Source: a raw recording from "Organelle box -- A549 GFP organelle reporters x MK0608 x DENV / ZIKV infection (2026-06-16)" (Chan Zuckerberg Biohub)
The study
Live A549 human lung adenocarcinoma cells carry one GFP organelle marker and one mCherry virus reporter. Wells are uninfected or infected with the virus matching the reporter, and receive MK-0608, an inhibitor of viral genome replication, or its solvent DMSO.

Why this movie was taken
It is one of 16 fields of the Zika plus DMSO condition, to be compared with uninfected and MK-0608 (30 µM) wells; fields of a well may overlap and are not independent replicates. Top left: GFP-G3BP1, a stress granule marker (maximum projection, which may not span the whole cell depth). Top right: label-free phase, one plane. Bottom left: mCherry pAL17, a ZIKV translocation sensor; from general knowledge, such sensors are anchored in the endoplasmic reticulum and move to the nucleus if cut by viral protease. Bottom right: merge, GFP green, mCherry magenta. Spinning-disk confocal, 0.353 µm per pixel, gamma 0.7, fixed contrast; the brightest parts can saturate. Four frames, at 0, 6, 12 and 18 h after the first; filming began a few hours after virus was added, dose not given. Cells can move, divide or detach unseen between frames. Bleaching, drift and focus are uncorrected.

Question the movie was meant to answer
Do the distributions of G3BP1 and of the sensor, and the look of the cells, change over 18 h in this well, and if so, when and in which cells?

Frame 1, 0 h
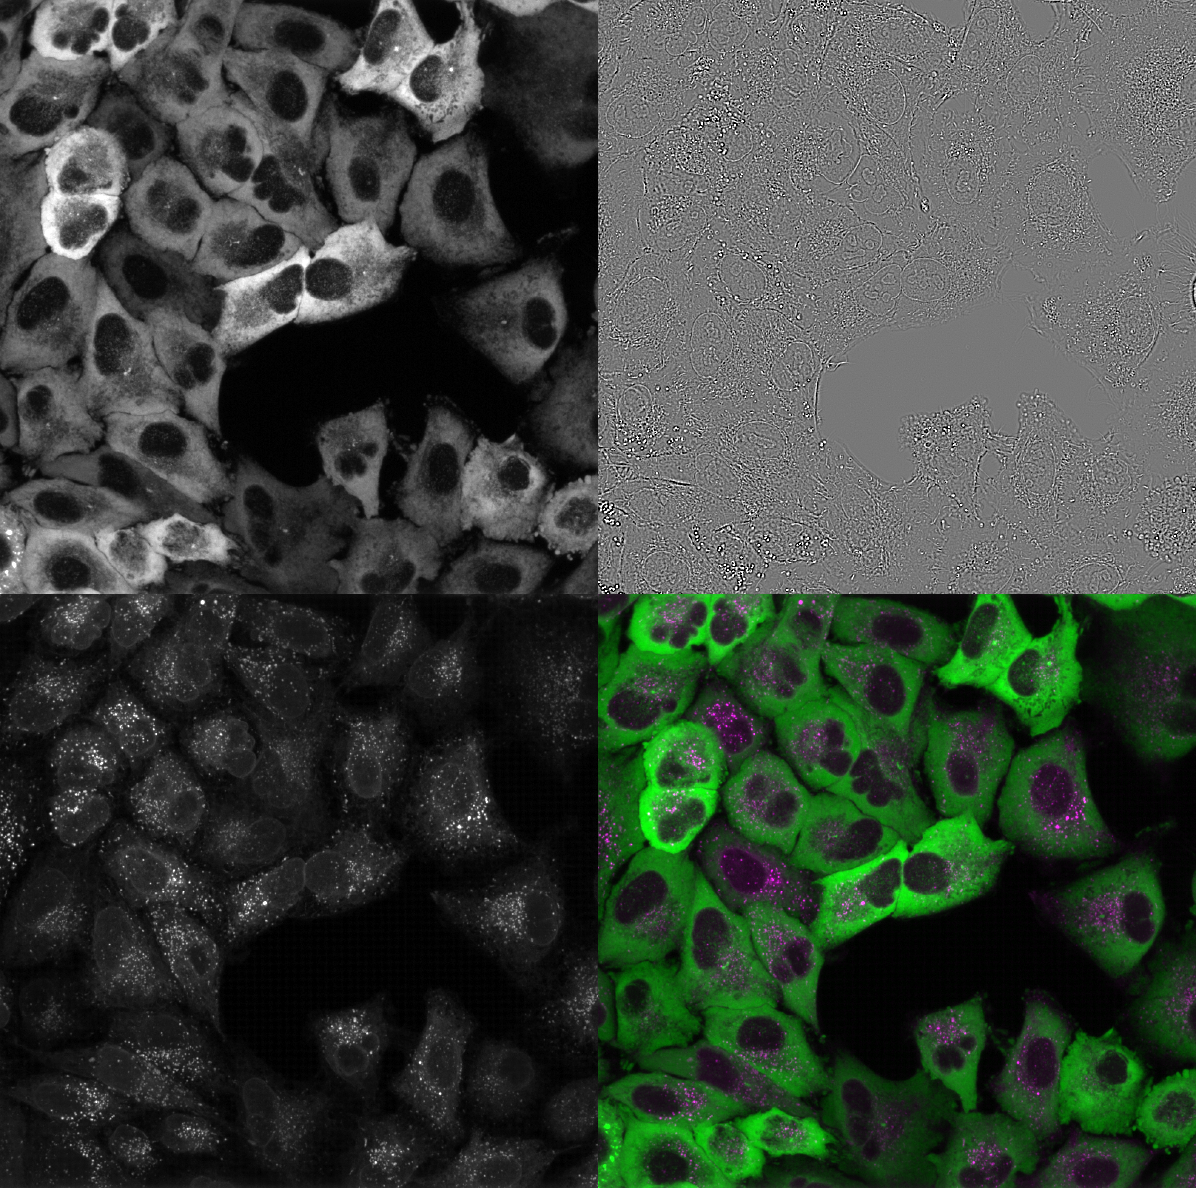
These A549 lung epithelial cells are set up to report two consequences of Zika infection. G3BP1 is a cytosolic RNA-binding protein; when stress stalls translation, it condenses with untranslated mRNA into stress granules, a response that Zika is known from other work to dampen. The pAL17 sensor should sit on the ER, where Zika makes its polyprotein and replicates its RNA; viral NS2B-NS3 protease would cut it and free mCherry to enter the nucleus. With only DMSO present, replication is not blocked by drug, so sensor cleavage could build up over the coming hours.

A few hours after virus addition, most cells look unstressed and show no clear sensor release. G3BP1 fills the cytoplasm smoothly and is excluded from nuclei, at levels that vary between cells, probably reflecting expression. Isolated G3BP1 foci occur in a few cells, including the bright pair beside the upper gap and a cell at the lower left edge, too few to indicate a general response. The sensor forms a faint cytoplasmic haze, nuclear rims and perinuclear puncta, perhaps mCherry accumulating in lysosomes. Some nuclei, notably in G3BP1-poor cells, carry slight sensor signal, which could be early cleavage, basal leak or overlying ER. Cells remain spread and attached around an open gap; several have lobed or multiple nuclei, already present at this stage.

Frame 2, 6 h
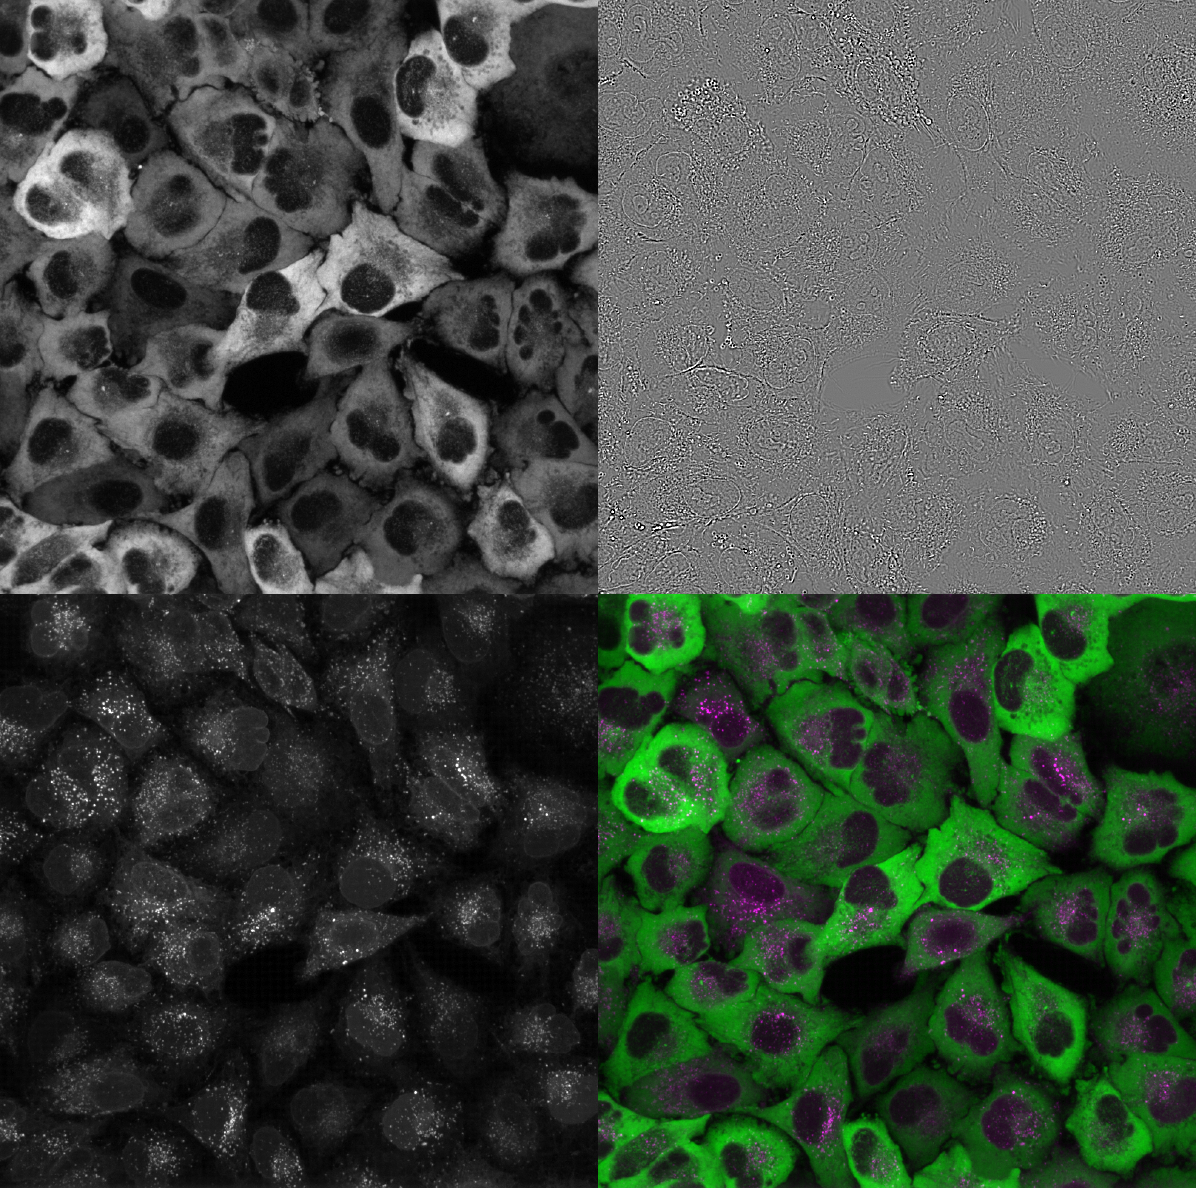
The cells have mainly behaved as a motile, healthy-looking epithelium, with no field-wide response to virus. Over 6 h they spread and crawled into the open space, leaving two small slits where the wide gap had been. A spindle-shaped, G3BP1-poor cell now lies between the slits, and the G3BP1-rich pair at the old margin extends angular protrusions. Division may have added cells, but the interval is too long to show it.

G3BP1 remains smooth and cytoplasmic, so stress granules have not formed broadly; the few earlier foci are less evident or no longer traceable. This fits unstressed cells or viral dampening equally well. The sensor still sits mostly in perinuclear puncta. More nuclei show as faint filled discs, but well below the puncta, so this could be slight cleavage or leak, not clear translocation. The G3BP1-rich doublet at the left no longer shows a clear boundary between its nuclei, perhaps through overlap, fusion or incomplete cytokinesis.

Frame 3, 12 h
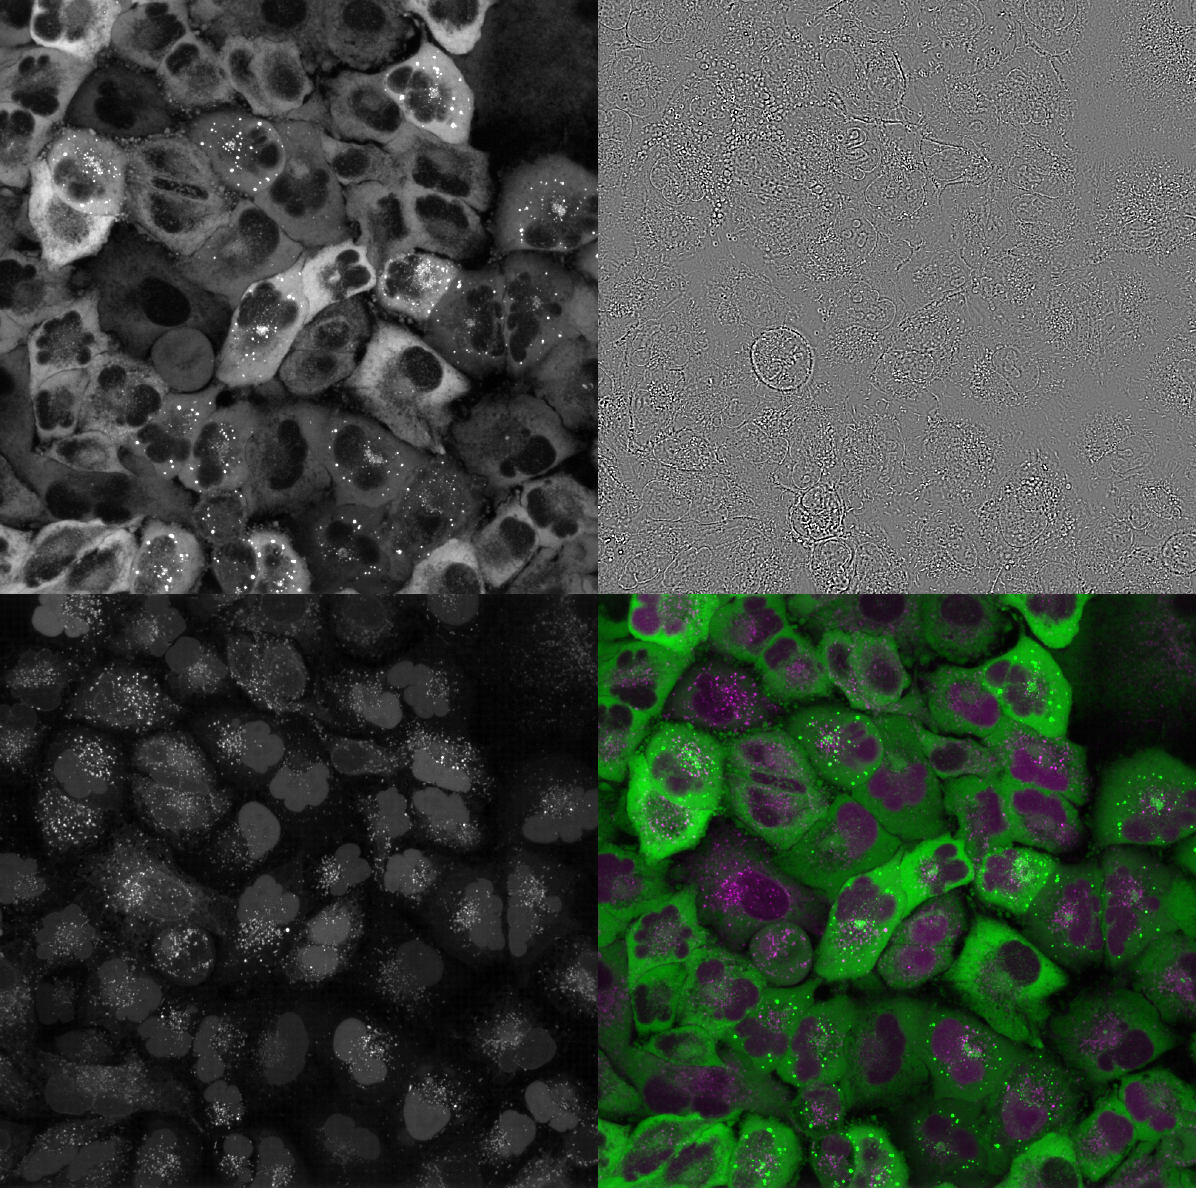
Infection now appears to be productive in much of the sheet. Sensor fills many nuclei as smooth discs, some lobed, while the haze around them fades; the typical nucleus is now almost three times brighter than the adjacent cytoplasm, against about equal at 6 h. This fits NS2B-NS3 cutting pAL17 on the ER and freeing mCherry, and uninfected wells show no such shift at this time.

G3BP1 has condensed into bright foci in about sixteen cells, often with a perinuclear cluster, so any viral dampening is incomplete. Double-stranded viral RNA probably activates PKR, which phosphorylates eIF2α in Zika-infected A549 cells (PMC10653888), stalling translation. Release and granules only partly coincide: several filled nuclei belong to cells with smooth G3BP1, so granules may be transient, or follow release in only some cells. A G3BP1-rich angular cell at the closed gap has a faintly filled nucleus but no granules.

Cells have closed the slits. Where the spindle-shaped cell had entered the gap lie two small, strongly sensor-filled nuclei in G3BP1-smooth cytoplasm, probably its daughters. A different G3BP1-poor cell, left of centre, keeps cytoplasmic sensor; beside it a cell has rounded, with G3BP1 no longer excluded from a nucleus, suggesting mitosis, though early death is possible. The left doublet again shows a boundary, with granules mainly in one partner, which argues against fusion.

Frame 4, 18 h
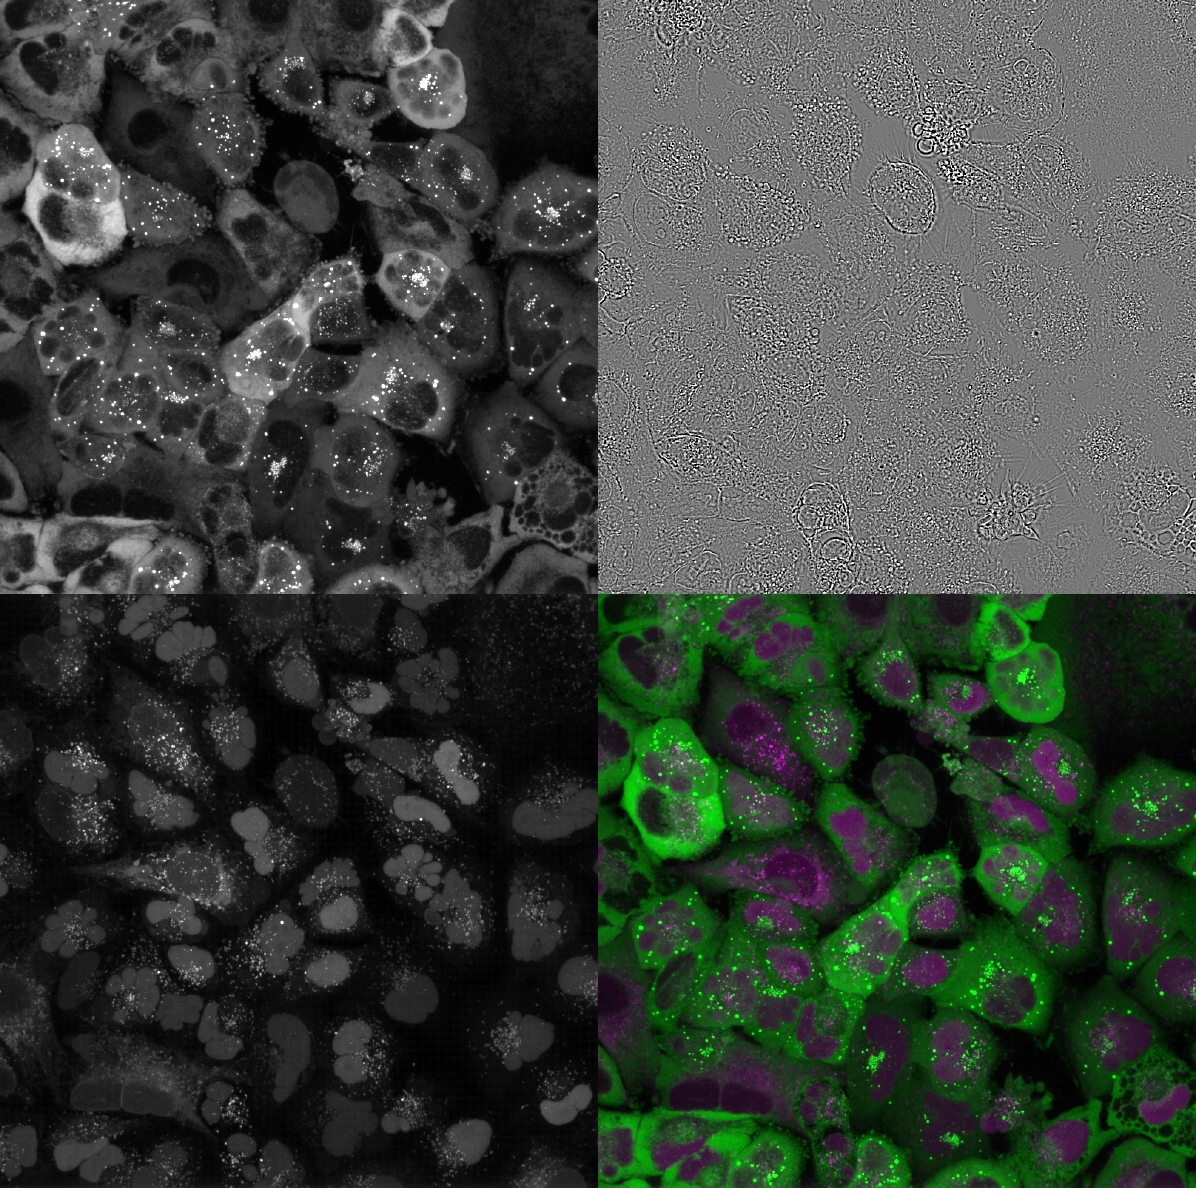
Infection now shows in both sensor and stress responses across most of the sheet, and the cells have begun to suffer. G3BP1 foci have spread to most cells, roughly three in five. The kidney-shaped nucleus in the lower sheet was already sensor-filled at 12 h while its G3BP1 was smooth; that cell now has a dense perinuclear cluster, so granules can follow release. The two sensor-filled cells at the closed gap have done the same. The angular cell, its nucleus only faintly filled before, has also formed granules. A few filled cells stay smooth, so granules are delayed, transient or suppressed there.

Cells without clear release, including the G3BP1-poor cell left of centre, now drawn out into a spindle, and the lower partner of the left doublet, also lack obvious granules, probably because they are uninfected or lagging.

Cells have retracted and gaps have reopened around blebbed remnants, whereas uninfected wells keep filling in. One lower-right cell is packed with vacuoles around a compressed, sensor-filled nucleus, resembling the ER-derived vacuolation reported for Zika (reviewed in PMC6971992). A newly rounded cell beside a gap could be mitotic or dying. The earlier round cell is gone; two small neighbours there, both with sensor-filled nuclei, may be its daughters.

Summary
A549 cells reported Zika infection through the ER-anchored sensor, which viral NS2B-NS3 protease should cut to send mCherry into the nucleus, and through G3BP1, which condenses into stress granules when translation stalls. At 0 h, G3BP1 was mostly smooth and cytoplasmic, with rare foci, and sensor lay in haze, nuclear rims and puncta. By 6 h, cells had crawled into the open gap; some nuclei held faint sensor, too weak to call cleavage. By 12 h, sensor filled many nuclei and about sixteen cells carried G3BP1 foci. This fits accumulating viral protease and RNA; dsRNA sensing by PKR, which drives eIF2α phosphorylation in Zika-infected A549 cells (PMC10653888), probably triggers the granules, but neither was measured. By 18 h, sensor-filled nuclei and granules were widespread, although some cells lacked one or both. Cells had retracted, gaps had reopened around blebbed remnants and one cell was packed with vacuoles. Infection therefore seems to outlast an initially healthy, motile phase, then progress asynchronously.

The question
Yes, at 6 h resolution. Sensor redistributes between 6 and 12 h and extends further by 18 h: about 10% of measured nuclei exceed twice their surrounding cytoplasm at 6 h, about two thirds at 12 and 18 h. Detected G3BP1 foci rise from about 125 (0 and 6 h) to 340 and 580. Retraction and damage are plain only at 18 h. The cell with the kidney-shaped nucleus and the two cells at the closed gap gained granules after sensor release (12 to 18 h), while a few filled cells remained smooth; no general order can be set. Two other fields of this well changed alike. Two uninfected fields, one per well, stayed near baseline in both readouts, making virus the likely cause. In one Zika plus MK-0608 field, release was later and weaker and granules were confined to a few cells at 18 h, consistent with the foci depending on replication. One well per condition cannot settle this.

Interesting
1. Three G3BP1-poor cells (upper left, left of centre and a large binucleate cell lower left) keep cytoplasmic sensor without clear nuclear filling at 18 h. They may be uninfected, or low G3BP1 may disfavour infection, as G3BP1 depletion lowers Zika titre in Huh7 cells (PMC6613768). Confidence is very low: the G3BP1-rich lower doublet partner also resists, and across three fields G3BP1 level shows no consistent relation to release. Stain for NS3 or dsRNA against GFP level, and test G3BP1 knockdown and rescue.

2. Many G3BP1 foci gather beside the nucleus. They could be stress granules transported along microtubules, or G3BP1 recruited near viral replication sites, with which it co-sediments in other cells (PMC6613768). The clustering is clear, its meaning uncertain. Co-stain dsRNA, TIA1 and eIF4G, add cycloheximide, and compare PKR-knockout cells.

3. One cell at 18 h has large vacuoles around a compressed, sensor-filled nucleus. This could be paraptosis-like ER swelling, or endolysosomal vacuolation. The vacuoles are certain, their origin is not. Image the SEC61B line with a lysosomal dye, and count such cells in MK-0608 and uninfected wells.

